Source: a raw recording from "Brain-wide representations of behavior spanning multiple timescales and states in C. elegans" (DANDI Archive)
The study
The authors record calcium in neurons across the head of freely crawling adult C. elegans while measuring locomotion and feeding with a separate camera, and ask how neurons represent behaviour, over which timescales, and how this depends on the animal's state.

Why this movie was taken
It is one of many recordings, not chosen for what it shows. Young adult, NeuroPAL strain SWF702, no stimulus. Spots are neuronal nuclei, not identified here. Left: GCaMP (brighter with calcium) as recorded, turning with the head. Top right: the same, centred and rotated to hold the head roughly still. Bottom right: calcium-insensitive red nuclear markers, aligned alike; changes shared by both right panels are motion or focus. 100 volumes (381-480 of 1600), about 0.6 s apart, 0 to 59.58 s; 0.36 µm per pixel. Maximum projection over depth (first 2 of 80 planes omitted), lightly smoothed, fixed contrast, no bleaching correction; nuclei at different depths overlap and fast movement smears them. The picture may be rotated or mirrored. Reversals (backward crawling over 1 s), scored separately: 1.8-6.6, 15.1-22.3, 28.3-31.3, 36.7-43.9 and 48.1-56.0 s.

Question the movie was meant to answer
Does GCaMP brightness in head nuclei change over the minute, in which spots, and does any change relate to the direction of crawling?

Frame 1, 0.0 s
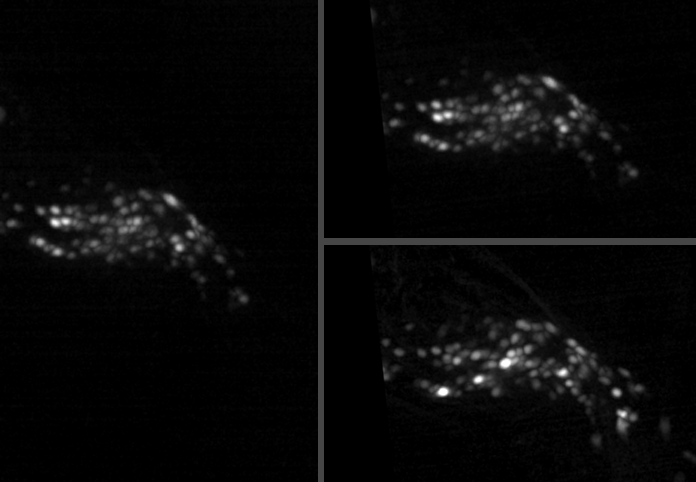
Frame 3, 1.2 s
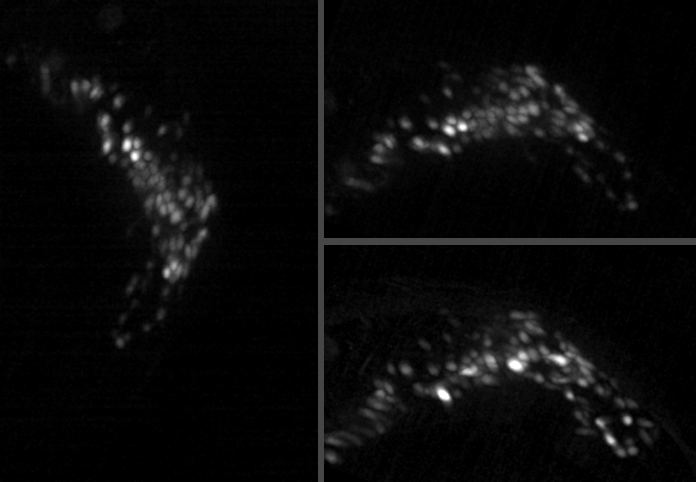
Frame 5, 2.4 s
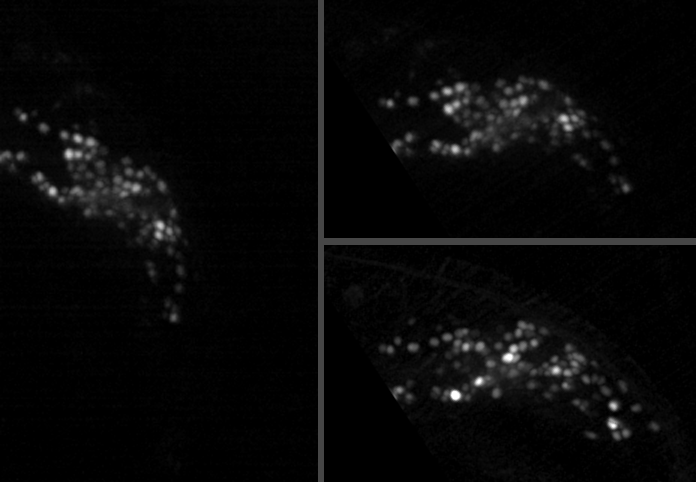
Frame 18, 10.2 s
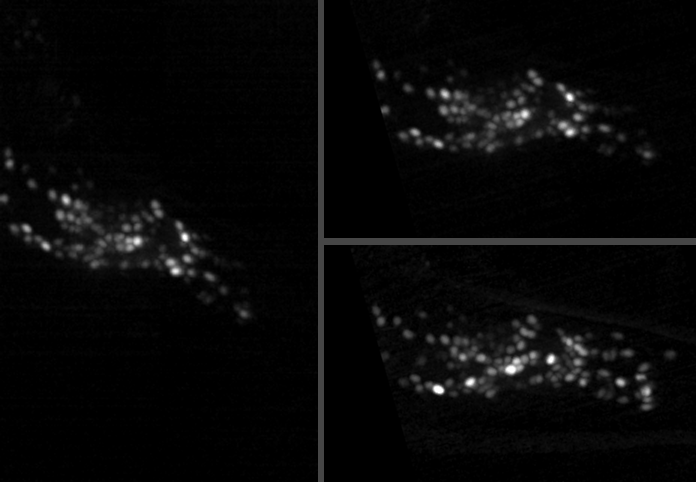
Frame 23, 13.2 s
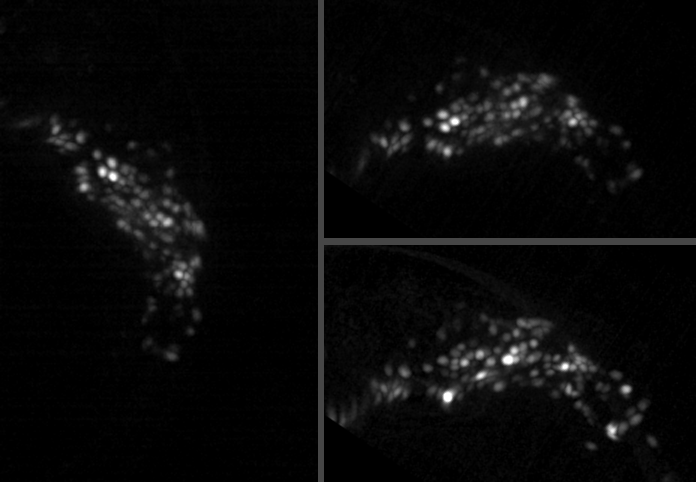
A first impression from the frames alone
The ventral nucleus's level at reversal end, rather than reversal length, may predict whether a large ventral turn follows. Seen: GCaMP relative to red at reversal end was about 1.0 after the first reversal, which led to ventral bending and then straightening without a 140-degree turn. It was about 1.9, 1.5-1.7, 2.2 and 1.8-2.0 after the next four, all followed by large ventral turns. The third reversal (3.0 s) was shorter than the first (4.8 s) yet ended in a turn, while the nucleus was still raised from the second. Established: longer reversals more often end in omega turns. Inference: a slowly decaying reversal signal could carry over and prime turning, so a short reversal soon after a long one still ends in a turn. There are only five events.

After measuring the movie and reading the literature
Reversal-linked nucleus before turns: five events only
In 1 of 1 worms where it could be measured, a nucleus near the belly side was dim at the end of the only reversal (1 of 5) without a big turn after it and bright before the other four, but 6 of 46 other nuclei, and the mere order of events, also set that first reversal apart, so prediction is not shown.

The tests this claim needs could not be run: there is one non-turn among five reversals, the cell is unidentified, and no other opened movie had comparable turns (0 of 9 complete reversals reached 135 degrees within seven seconds).

What was seen is real. In this worm a ventral nucleus was dim at the end of the first reversal, which led to no large turn, and bright at the end of the next four, each followed by a large turn. Its GCaMP/red was 0.95, 1.76, 1.47, 1.96 and 1.88, and independent optical flow gave 1.07, 1.49, 1.41, 1.83 and 1.88. The average ratio over nuclei did not rise, so bleaching or focus is not the cause. The head went +44 then about -70 degrees after the first reversal, and +189 to +204 within seven seconds of the others, the last cut off.

The third reversal was the shortest and began with the nucleus already at 1.30. Decay took 6-9 s above a floor of 0.5, so signal does carry over; slow nuclear indicator could contribute.

Prediction is not shown. The non-turn is also the first event. Order, and rotation undone in the reversal, correlate 0.9 with later rotation, as does the nucleus. Seven of 47 nuclei, this one included, were lowest after the first reversal, against about nine by chance. Measured up to the next reversal, the largest rotation (about +213) followed the lowest of the four bright levels. Against my own reading, 17 of 47 nuclei were highest after the first reversal, so any shared rise covers only a subset, and this nucleus separated the events second best of 47. Posture is a confounder: the turns are loops that the next reversal unwinds, and the record notes long coiling. But the second reversal began from nearly the same head angle as the first.

The raw data were reduced in ways that matter. Depth projection may merge a left-right pair; clipping lowers the brightest values in reversals 4 and 5; the 100-of-1600-volume excerpt limits the sample to five events. None of these makes the first value low.

Nearest known: AIB ramps faster in reversals that end in omega turns (PMC7338056), and SAAV predicts turn direction (PMC13246447). Ramp rate does not separate the events here. Carry-over between reversals is all that is left as new, and it rests on one reversal. Most likely this is a subset of reversal neurons that became more active during the minute. The dataset's labelled traces could test it.

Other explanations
(1) AIB-like turn coupling as published (about 15%). For: rises in reversals, peaks near their end, stays high into the turn. Against: the published AIB correlate is ramp rate, and here reversals 3 and 5 ramped more slowly (0.065, 0.070 per s) than the non-turn (0.101); reversal 5 is partly clipped, reversal 3 is not. Identity unknown.
(2) Carry-over priming, the reader's inference (about 5%). For: reversal 3 was shortest, ramped least, began at 1.30 and still led to a loop. Against: one event; slow nuclear GCaMP decay could leave the residue; no manipulation; reversal 3's lower level preceded the largest rotation.
(3) Posture or path (about 12% as the main cause; overlaps the best explanation). Reversals 3-5 began from loops at about 149-247 degrees and backed out of them, so re-entry may follow from posture. Against: reversal 2 began at 71 degrees, much like reversal 1 at 56, and yet was followed by +189.
(4) Reversal length alone: correlation 0.46 with rotation within 7 s; reversal 3 is the exception.
(5) Bleaching, focus, projection overlap or clipping (about 3%): see observation details. A left-right pair merged by depth projection is not excluded.

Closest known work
Nearest: PMC7338056 (opened by passages; eLife 2020). AIB calcium ramps faster in spontaneous reversals followed by omega turns than in those followed by forward movement; AIB was activated and inhibited to test effects on turning; RIV rises just before turns; reversal-to-turn rate grows with time in reversal; it cites Gray 2005 for longer reversals being followed by omega turns. Same: reversal activity differing before turn and non-turn. Different: identified cell, many trials, manipulation, slope within a reversal. Left as new: only possible carry-over of level between reversals, resting on one event here; I did not see it in the passages read.
PMC13246447 (opened; Nat Neurosci 2026): SAAV activity in reversals predicts ventral versus dorsal turn beyond head curvature; SMDV and RIV scale with ventral turn angle; silencing SMB, SAA, SMD or RIV alters turn amplitude. Same: activity before the turn predicts it. Different: direction, many animals, NeuroPAL identities, posture controlled.
PMC8439659 (opened by passages): AVA correlates with curvature because long reversals culminate in omega turns at AVA's peak, the same kind of confound.
PMC11326294: preprint of PMC13246447, not opened.

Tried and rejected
Bleaching, focus or gain: rejected by red normalisation, background subtraction and the flat or falling global ratio. Ramp rate: does not separate turns from the non-turn here. Automatic tracks of other nuclei jumped, so I used optical flow, which recovered the hand-tracked nucleus. Reversal-correlation maps and zooms gave no clear matching ventral spot elsewhere. In the other movies reversal length did not correlate with rotation size (rho -0.35, p 0.35, n = 9). First population test failed on an overwritten file and was repeated.

